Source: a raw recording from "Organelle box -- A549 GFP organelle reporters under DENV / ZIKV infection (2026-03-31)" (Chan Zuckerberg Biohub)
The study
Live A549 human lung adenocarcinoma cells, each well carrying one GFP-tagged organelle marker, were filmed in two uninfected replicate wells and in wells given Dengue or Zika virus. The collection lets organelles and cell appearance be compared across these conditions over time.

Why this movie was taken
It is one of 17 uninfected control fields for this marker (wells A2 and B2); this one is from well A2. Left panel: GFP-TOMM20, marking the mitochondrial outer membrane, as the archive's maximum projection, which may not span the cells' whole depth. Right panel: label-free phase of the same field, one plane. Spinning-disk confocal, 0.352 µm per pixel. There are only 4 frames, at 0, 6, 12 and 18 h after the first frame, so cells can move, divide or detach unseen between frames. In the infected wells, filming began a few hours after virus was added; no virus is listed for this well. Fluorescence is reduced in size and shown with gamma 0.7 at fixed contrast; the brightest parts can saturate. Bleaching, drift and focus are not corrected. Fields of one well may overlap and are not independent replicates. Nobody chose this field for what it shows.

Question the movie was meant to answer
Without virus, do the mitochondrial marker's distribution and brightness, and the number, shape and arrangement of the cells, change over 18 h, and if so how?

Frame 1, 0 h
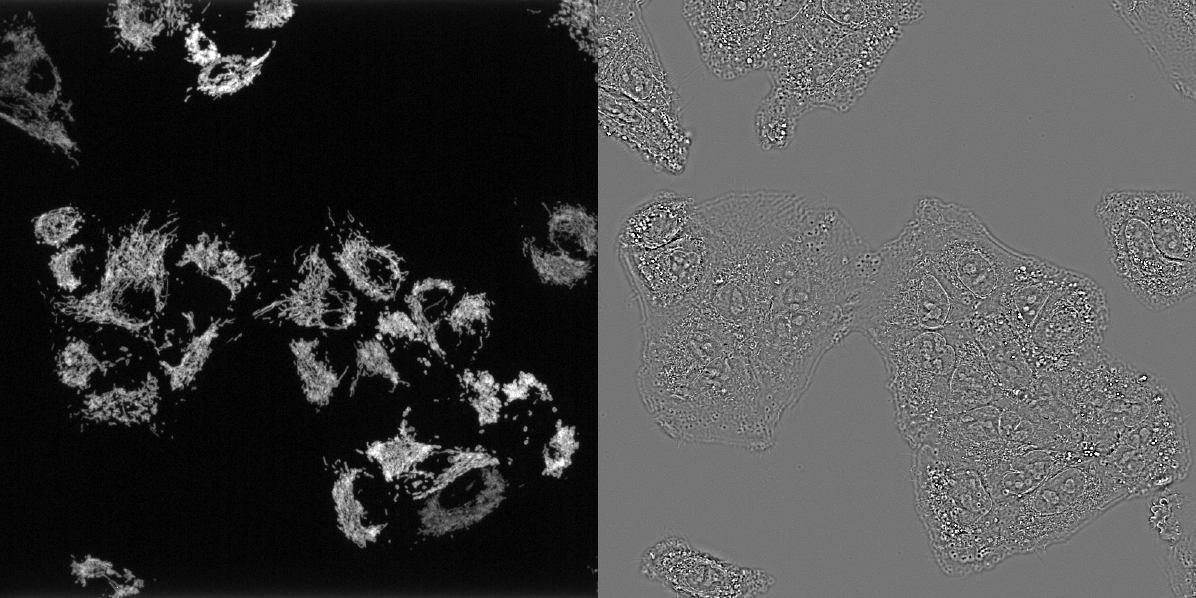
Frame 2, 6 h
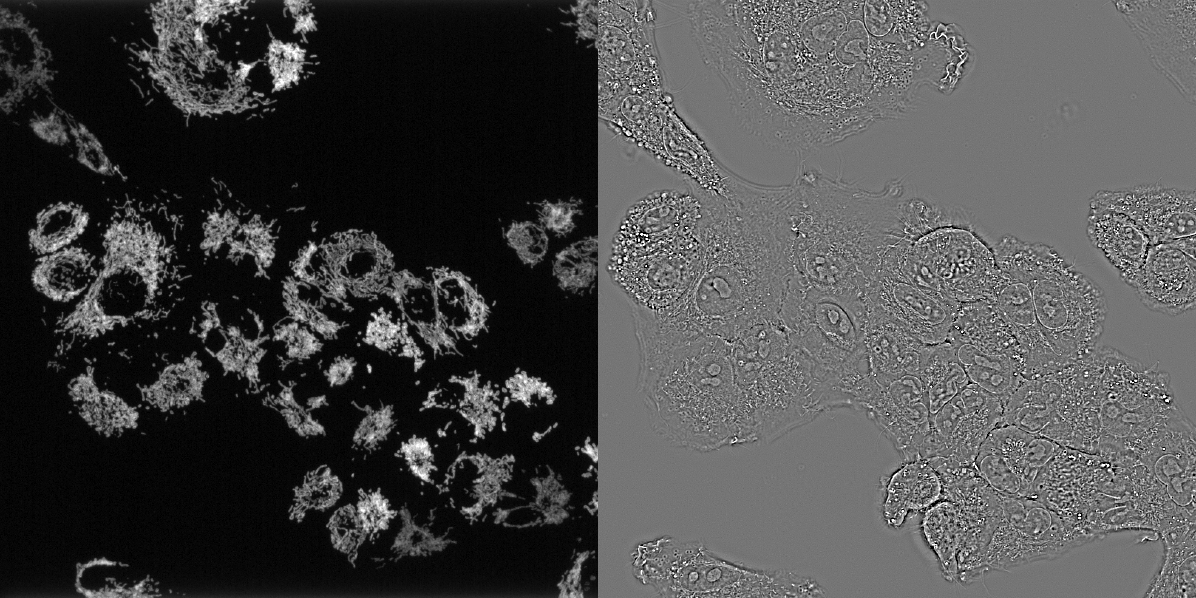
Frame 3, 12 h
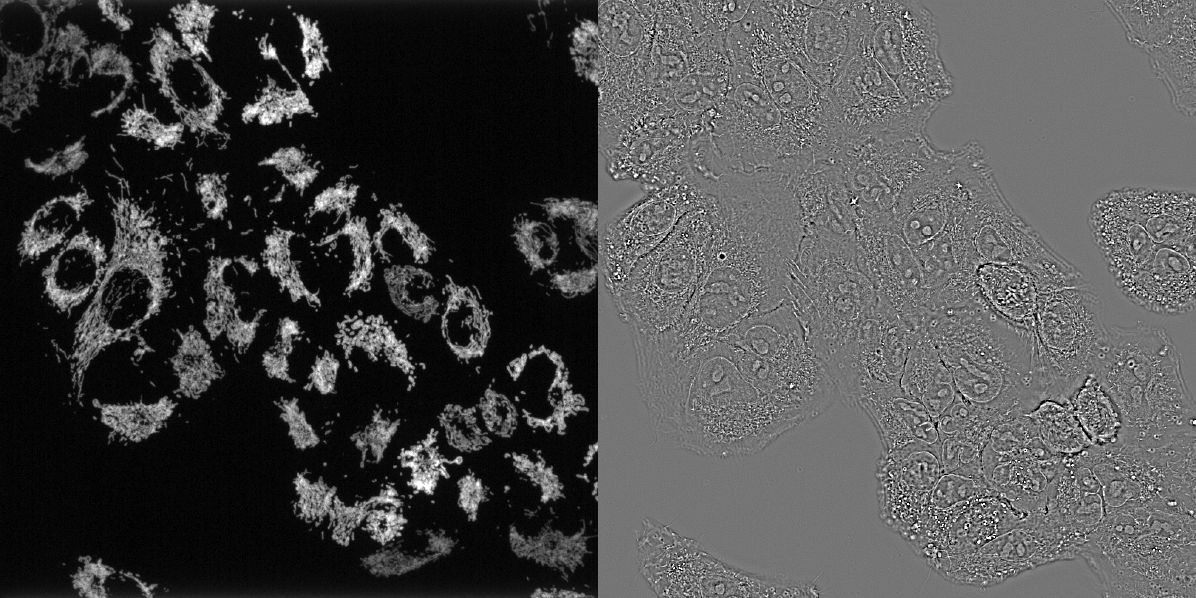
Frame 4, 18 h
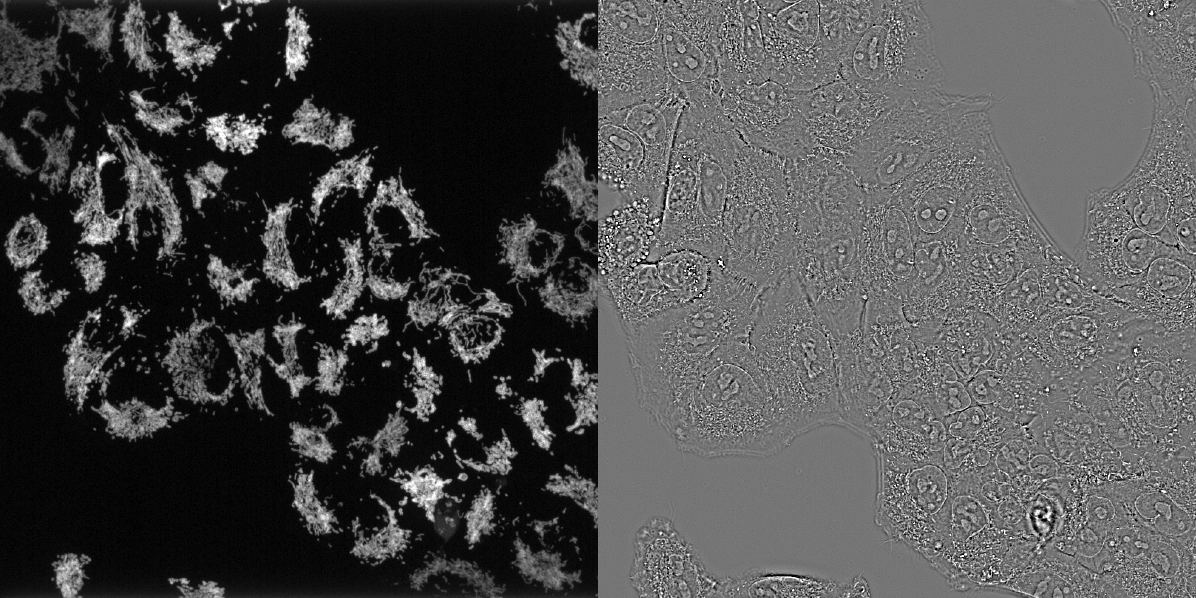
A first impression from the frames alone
A cell with short, rounded mitochondria may keep them to 18 h, and the fragmented cells tend to be bright. The cell with short, rounded mitochondria at 6 and 12 h has a candidate successor in nearly the same place at 18 h, again with short pieces. At 12 h its single mitochondria look wider than those of neighbours. A second bright cluster in the closed upper gap consists of short pieces at 18 h. Dim cells instead tend to show threads or diffuse networks. Inference: high GFP-TOMM20 dose may favour fragmentation, or a stable fission-dominated state may exist in a minority of cells. If dose matters, tag expression would confound comparisons with infected wells.

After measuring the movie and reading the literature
Stubby mitochondria in a cell, unrelated to brightness
A few uninfected lung cancer cells have short, stubby mitochondria beside neighbours with threads, but across four fields this was at most weakly tied to how brightly the tag glowed, and the frames are too far apart to show that a cell keeps them.

Two tests limit this finding. Same-cell persistence was not shown, and the tests of cause (untagged cells, fission rate, continuous filming) cannot be run here.

What is seen: in this uninfected field most cells carry mitochondrial threads or meshes, while one cell at 6 and 12 h carries short rounded pieces. Its isolated mitochondria fall at the 4th and 30th percentile for length in their frames, and are only slightly wide. Stubby or wide mitochondria are visible in 4 of 4 uninfected fields, in both wells.

At 18 h two short-piece clusters lie near its place, and two smaller nuclei appear where one large nucleus was. A division is possible. The near balance of GFP is weak support: 8 of 108 neighbouring cluster pairs would match within 5%. More generally, 45 clusters matched between consecutive frames in four fields kept their brightness rank (r 0.71) but not length (0.09) or coherence (-0.01). Width is inconclusive (0.25, interval crossing zero), although 10 of the 12 widest stayed in the top half. Matching covers only cells that moved little. In uninfected1_3 one cell looks wide and ring-outlined in all four frames, wider than a chosen neighbour in 4 of 4, but no frame is significant alone and its pieces are longer rather than shorter.

Brightness: over 387 cluster observations the relation with width is -0.02 and with coherence -0.04; a sort of 96 brightness-normalised tiles gives -0.01. Length gives -0.17, negative in 10 of 16 frames and on average in 4 of 4 fields, and the brightest quarter has the shortest pieces. That goes against my reading, but the sign reverses when isolated mitochondria supply the brightness, and length does not agree with the sort. A small dose effect is therefore open, not shown.

Could the display have produced it? Noise and dimming did not change length, and saturation is slight. The maximum projection can merge overlapping mitochondria and make thick, compact cells bright, so it could contribute to the bright-and-fragmented impression and hide links between pieces; reduced size limits width to about 2 px, near the resolution limit. It is unlikely to create separate round pieces in one cell while threads next to it stay sharp.

The nearest paper opened, PMC7993880, already describes short, swollen mitochondria in ordinary A549 culture, stained for endogenous Tom20 and lasting over four hours. The match is by resemblance, since those organelles are larger. What is left is a near-null comparison with tag brightness and an unproven hint that width lasts. I score it low. The practical point is that control wells contain such cells, so their presence in infected wells is not by itself an effect of virus.

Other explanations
1. High GFP-TOMM20 dose fragments mitochondria (about 10%). For: the striking clusters are at the 83rd-97th brightness percentile; length r -0.17, field mean negative in 4 of 4 fields; brightest quartile shortest; ZIKV and DENV movies r -0.28. Against: width, coherence and sort near 0; sign reverses with isolated-object brightness.
2. Geometry contributes to the bright look (about 65%, not exclusive). Wider isolated mitochondria have brighter peaks (r +0.37, positive in 15 of 16 frames); compact thick cells look brighter in a maximum projection. That light-path cause is inferred.
3. Mitosis or recent division (about 12%). A division between 12 and 18 h is possible, but the cell was flat with a large intact nucleus and short pieces at 12 h.
4. Stable fission-dominated state (about 5%). No fission was measured, and length does not persist in matched clusters; the test is small (45 pairs).
5. Different cells or chance at 18 h (about 40% for the main cell). Cells enter and rearrange between frames; the GFP balance is matched by 8 of 108 pairs.
6. Focus, noise or threshold artefact creates the 6-12 h appearance (under 5%). Neighbours are sharp in the same frames; dimming to 40% plus noise left median length unchanged.

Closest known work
PMC7993880 (opened in passages) is the nearest. Same: A549, short near-spherical or swollen mitochondria in ordinary culture, seen with endogenous Tom20 antibody or MLS-EGFP; single swollen organelles followed for over 4 h. Different: it stresses differences within a cell and larger organelles, and reports no fission of them. Left as new: only a comparison of shape with GFP-TOMM20 brightness between cells, which is close to null, and an unproven suggestion of cell-level persistence to 18 h. Captions of Fig 1, Fig 3 and S1 Fig suggest related morphology; figures not viewed.
PMC9707766 (abstract only): overexpressed TOM20 relocates partly to lysosomes with ATP13A2; no dose-shape relation in the abstract. PMC8301041 (abstract only): Tom20 abundance gradients within cells.

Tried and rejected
Skeleton branch lengths did not separate fragments from threads. The blinded classes agree with width (rho +0.57) and coherence (-0.58) but go slightly the opposite way for object length (+0.24), so length is a weak proxy. They also correlate with isolated-object brightness (+0.27, p 0.02) and with lower total GFP (rho -0.21, p 0.04); the first favours the geometry reading or a small dose effect, the second goes against dose. Texture scale did not separate the wide cell well: 1.14-1.18 against 1.05-1.14, equal at 12 h. The main cell's coherence is low at 12 h (9th percentile) but ordinary at 6 h (36th), and the candidate successors are at the 69th and 72nd, against a lasting state. A claim of lasting state with conserved GFP through division, made in the first version, was withdrawn after a check. Checks ended in code errors; the tile identity is from the printed part of a check. Units are mitochondrial clusters, some cut or merged; the sort was by one reader who had seen the fields.

